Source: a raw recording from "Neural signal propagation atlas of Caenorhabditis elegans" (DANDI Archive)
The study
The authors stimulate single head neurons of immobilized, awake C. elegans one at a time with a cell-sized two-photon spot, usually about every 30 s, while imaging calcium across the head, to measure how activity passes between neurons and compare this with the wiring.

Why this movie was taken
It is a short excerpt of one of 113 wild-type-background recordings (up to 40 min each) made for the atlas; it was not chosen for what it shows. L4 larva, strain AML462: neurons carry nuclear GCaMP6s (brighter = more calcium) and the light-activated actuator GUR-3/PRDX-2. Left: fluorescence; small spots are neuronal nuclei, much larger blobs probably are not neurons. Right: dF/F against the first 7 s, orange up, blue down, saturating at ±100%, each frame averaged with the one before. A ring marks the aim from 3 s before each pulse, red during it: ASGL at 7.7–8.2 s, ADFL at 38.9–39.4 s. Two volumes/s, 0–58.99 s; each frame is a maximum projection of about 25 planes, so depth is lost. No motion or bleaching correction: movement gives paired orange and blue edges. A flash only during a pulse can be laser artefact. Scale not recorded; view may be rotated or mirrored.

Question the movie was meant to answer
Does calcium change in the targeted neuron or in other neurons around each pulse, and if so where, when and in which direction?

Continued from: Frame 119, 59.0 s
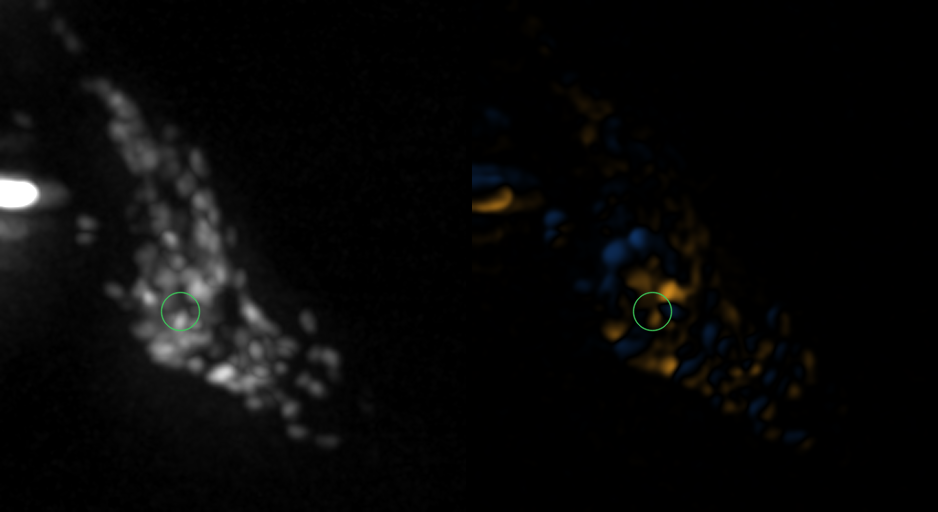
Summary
Head neurons of the worm communicate through synapses, gap junctions and neuropeptides. Light acting through GUR-3/PRDX-2 should depolarize one neuron, and nuclear GCaMP6s reports the resulting calcium with a lag. The network began near rest. After its pulse (7.7–8.2 s), the nucleus at ASGL's aim was about 90% above baseline by 8.5 s. A later, larger signal just beside it, perhaps an overlapping neuron, peaked at 12–13 s; both neared baseline over the next 25 s or so. A neighbour rose from about 9.5 s, peaked near 15 s at about three and a half times baseline and declined slowly until about 39 s. Its flicker at 32–36.5 s matched movement and was not a second rise. Two deeper neurons climbed gradually between about 16 and 30 s. After ADFL's pulse (38.9–39.4 s), a nucleus on the edge of the aim brightened from 41.0 s, peaked at about four times baseline at 43–45.5 s and was weak by 53 s. Two nuclei beside it rose gradually from about 42–44 s, and another inside the aim rose slowly from about 44 s to half above baseline by 51–55 s and stayed raised. Several nuclei above ASGL dimmed gradually throughout. Depth movement made many nuclei flicker together all along.

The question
The movie answers this partly. Calcium rises in ASGL (clear at 8.5–9.0 s with the light off, still present at 18.0 s), too long for laser artefact, although an overlapping neuron probably contributes later. After ADFL's pulse, two nuclei within the aim rise, one quickly (from 41.0 s) and one slowly (from about 44 s), so ADFL's response is probable but cannot be assigned. Other neurons also rise: one about 1.5 s after ASGL's light ended, which becomes active again after ADFL's pulse, and another beside ADFL's aim from about 42–44 s. Their timing allows signal spread, but stray light and spontaneous activity remain possible. No decrease is convincingly tied to either pulse. Repeated pulses and depth-resolved traces are needed.

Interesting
First, ASGL's neighbour outlasts ASGL's early response, taking about 14 s to fall by half from its peak, and rises again only after the second pulse. It may be a shared target of both chemosensory neurons, or lie where stray light reaches it. The two episodes are clear; the mechanism is a guess. Identify the neuron, then compare repeated ASGL and ADFL pulses with sham pulses and with *unc-31* mutants, which are impaired in dense-core vesicle release.

Second, the fast nucleus at ADFL's aim starts about 1.5 s after the light ends, much like ASGL's neighbour, whereas the nucleus at ASGL's aim responds within about half a second. The fast nucleus may therefore be downstream, and the slowly rising one inside the aim could be ADFL, with a weaker actuator or different calcium channels. Confidence is fairly high in the delays, low in the identities. Vary pulse length and aim, with single-cell labels.

Third, one nucleus above ASGL, among the brightest at 0.0 s, loses about 40% by 59.0 s, while the typical nucleus does not dim, which argues against uniform bleaching. It could be leaving a high-calcium state that began before the excerpt, but it also shares some of the flicker of neighbouring nuclei, so drift in depth is a strong alternative. Confidence is low; a calcium-insensitive nuclear marker and the earlier recording would test it.

